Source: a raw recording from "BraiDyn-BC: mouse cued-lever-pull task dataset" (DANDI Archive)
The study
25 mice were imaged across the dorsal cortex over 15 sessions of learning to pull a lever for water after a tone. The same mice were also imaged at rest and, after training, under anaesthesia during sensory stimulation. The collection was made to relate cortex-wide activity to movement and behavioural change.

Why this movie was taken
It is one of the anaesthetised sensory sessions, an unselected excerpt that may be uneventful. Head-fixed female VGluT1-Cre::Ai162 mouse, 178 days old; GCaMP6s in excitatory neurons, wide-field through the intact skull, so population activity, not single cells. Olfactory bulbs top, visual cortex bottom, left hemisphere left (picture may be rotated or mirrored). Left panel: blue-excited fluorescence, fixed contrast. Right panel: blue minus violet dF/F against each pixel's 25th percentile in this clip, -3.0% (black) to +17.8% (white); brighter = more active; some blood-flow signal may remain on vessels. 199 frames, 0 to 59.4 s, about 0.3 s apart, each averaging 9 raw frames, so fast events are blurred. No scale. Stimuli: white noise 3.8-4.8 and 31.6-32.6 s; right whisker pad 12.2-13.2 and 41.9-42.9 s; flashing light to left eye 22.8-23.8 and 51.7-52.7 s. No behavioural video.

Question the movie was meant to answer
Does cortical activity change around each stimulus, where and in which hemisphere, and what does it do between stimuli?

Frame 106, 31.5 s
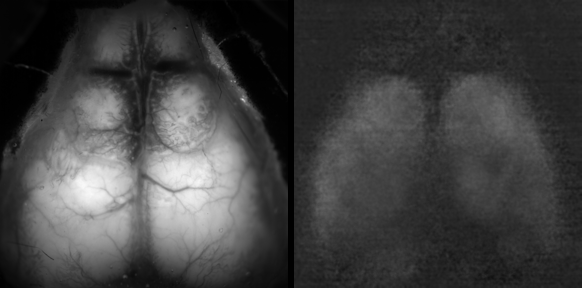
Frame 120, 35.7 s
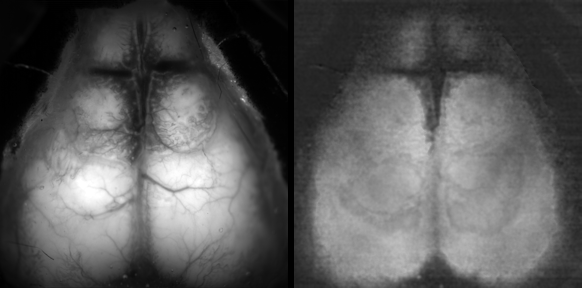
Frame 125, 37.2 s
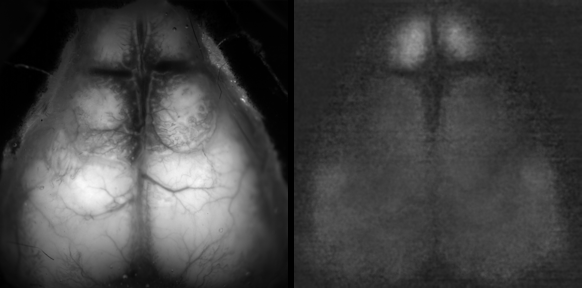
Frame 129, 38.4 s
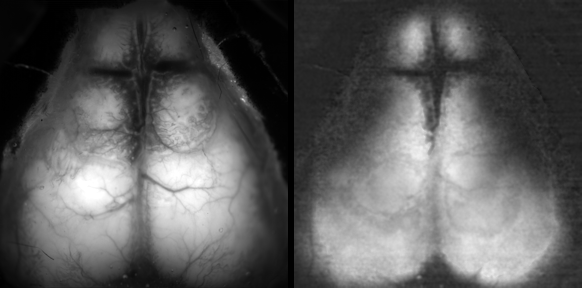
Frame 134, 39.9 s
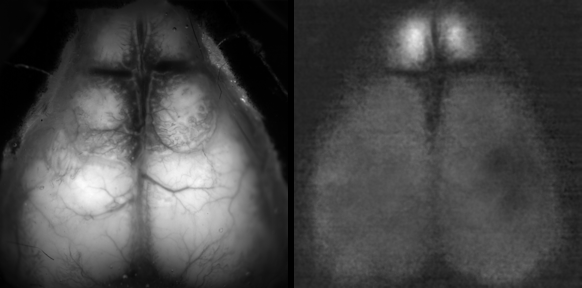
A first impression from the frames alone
Frontolateral cortex is shut out of a strong wave behind a nearly fixed border, then fires alone. Seen: from 37.5 to 39.0 s medial frontal, limb and visual cortex fire strongly while frontolateral cortex on both sides stays near baseline; the oblique border looks the same at 38.4 and 39.0 s. As the wave ends, the excluded strips rise on both sides (39.6-40.5 s) while their neighbours fall. Inference: a refractory or actively inhibited zone blocks the front, then is released. The mirror symmetry suggests a thalamic or callosal gate rather than two local accidents.

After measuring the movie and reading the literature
Slow wave skips the frontolateral cortex, which fires afterwards
In one anaesthetised mouse, 5 of 28 brain waves over two days largely left out a mirror-image strip at the front and side of the cortex, and in the clearest case the strip then fired weakly on its own; the strip behaves as a partly separate zone in other mice too, but no wave skipped it so completely there, and the cause is unknown.

What cannot be shown comes first. The proposed gate or inhibition cannot be tested with excitatory calcium alone, border motion cannot be tested in 0.3 s averages, and a sharp standing seam was tested in this clip and found weak. No wave in two other mice (0 of 23) spared the strip to the same degree.

What is seen is clear. Under anaesthesia the cortex alternates between silence and waves. At 37.5-39.3 s medial frontal and visual cortex rose to about 14% dF/F while a strip along the front and side of both hemispheres stayed at 1-3%, part of which may be scattered light. At 39.3 s the strip was at 0-1%; by 40.2 s it had climbed to about 4% as the rest fell. Raw blue fluorescence shows the same sequence, so correction, baseline choice or averaging did not create it. The strip's share of the wave was 0.08, lowest of 14 peaks, and robust to the assumed calcium decay. Across four anaesthetised movies, 5 of 51 clear waves were at or below 0.31: 1 of 13 here and 4 of 15 in the same mouse next day. After an initial outward step the border held on five of six lines and crept on one.

Refractoriness predicts a strip more recently or strongly active than its neighbours. Both had been quiet for 1.2 s and the strip had been the less active. Prior strip activity did not predict exclusion (rho -0.09). Time since its activity did weakly (rho 0.30), but so did time since posteromedial activity (0.34). Next day exclusion followed about 4.5 s of strip silence. Release is no rule either: 11 of 41 strip-only episodes under anaesthesia followed posteromedial-only activity.

The better account is a standing division that usually stays coupled. With the event removed, the zone emerges as a correlation cluster here (overlap 0.88), next day (0.74), in two other mice (0.63, 0.79) and awake (0.73), without global-mean removal. The number of clusters was chosen after the fact and two clusters fit less well here (0.58). The next day shows the same map (r 0.94, 0.91) and its complement (-0.90). Bilateral symmetry then needs no special gate, though none is excluded. A slow crossing remains possible: at 8.4 s the strip also fired late.

The source paper's passages do not report this. The nearest opened study describes sub-regional standing waves and symmetric modes but says spontaneous waves ignore area borders; two others restrict analysis to widespread waves. Partial waves are a known kind. What is left as new is one mouse with a repeated, symmetric frontolateral exclusion, its cause untested.

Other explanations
1. Local refractoriness (about 15%). FOR: 2.7 s after the last peak, among the shortest intervals in the clip; recruitment rises weakly with time since FL activity (rho 0.30, p 0.037, 51 waves, not independent; same mouse alone p 0.085). AGAINST: time since posteromedial activity predicts as well (rho 0.34), so it is not local; FL prior activity was lower than its neighbours' (1.38 vs 1.76) and both had been silent 1.2 s; prior FL activity does not predict (rho -0.09); next day FL was excluded at 36.3 s after about 4.5 s of FL silence.

2. Active inhibition then release (about 5%; cannot be run, only excitatory cells imaged). AGAINST release as a rule: of 41 FL-alone episodes under anaesthesia, 11 follow a posteromedial-alone frame within 2.4 s.

3. One slow front that finally crosses (about 20%, may coexist). FOR: at 8.4 s FL also fired 1.2-1.8 s late; border moves in the first 0.3 s and left line 2 creeps; weak seam in this clip. AGAINST: FL dips to 0-1% at 39.3 s before rising, right border holds, left FL starts posterolaterally. Unbinned frames not available.

4. Wave origin decides recruitment (compatible): less FL recruitment when visual leads medial (rho -0.44, p 0.001); visual/medial ratio rho -0.66; in the same mouse -0.55 and -0.39.

5. Processing, illumination or blood-flow artefact (under 3%).

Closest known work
All opened papers were read as passages only.
NEAREST: PMC8055070 (opened): cortex-wide voltage waves in anaesthetised mice; mixed wave types, standing waves within sub-regions, modes with hemispheric symmetry. Differs: states that spontaneous activity propagates unaffected by area boundaries. Left as new: a repeated, mirror-symmetric frontolateral exclusion with a later FL-only event, in one mouse.
PMC5401891 (opened): conserved slow-wave motifs; only events recruiting at least 50% of the field; very lateral and frontal regions not imaged.
PMC7189682 (opened): ketamine/xylazine waves; criteria rule out partial waves, thereby acknowledging them.
PMC10011502 (opened): several propagation modes per mouse, one hemisphere.
PMC7835516 (opened): rat isoflurane bursts with local asynchrony and thalamic role, but crossing the cortex in about 100 ms and bilaterally asynchronous.
PMC5328594 (opened): spontaneous motifs attributed largely to intracortical projections, citing Mohajerani 2013.
Tried, unavailable: PMC3928052, PMC6608481, PMC6632233. Macroscale modules are recalled from that work; memory only.

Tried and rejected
Violet-subtraction or brightness artefact: rejected.
Time-locked to a stimulus: main event is 4.9 s after the last stimulus ended (32.6 s) and before the next (41.9 s); however two next-day exclusions (33.9, 36.3 s) follow a flash at 32.3-33.3 s, so light may favour them. The flash wave at 53.1 s here was only mildly reduced (0.51).
Greater prior local activity as cause: not supported.
Global-mean removal as cause of the clusters: rejected, same IoUs without it.
Plain front-back gradient: r 0.68 against the oblique event map, versus 0.84-0.96 for data-derived PC1 maps.
Sharp standing seam in the main clip: tested, weak.
Difference between mice: 5 of 28 vs 0 of 23 waves is suggestive only; waves are not independent.
Binning: 0.3 s averages blur fast fronts; they cannot create an FL gap lasting five frames, but could hide border motion. A 25th-percentile baseline shifts levels, not the raw pattern. One-minute excerpts limit frequency estimates.
Cannot be run here: unbinned border motion, interneuron or thalamic recording, full sessions. Fifth movie (other mouse, awake task) not opened.

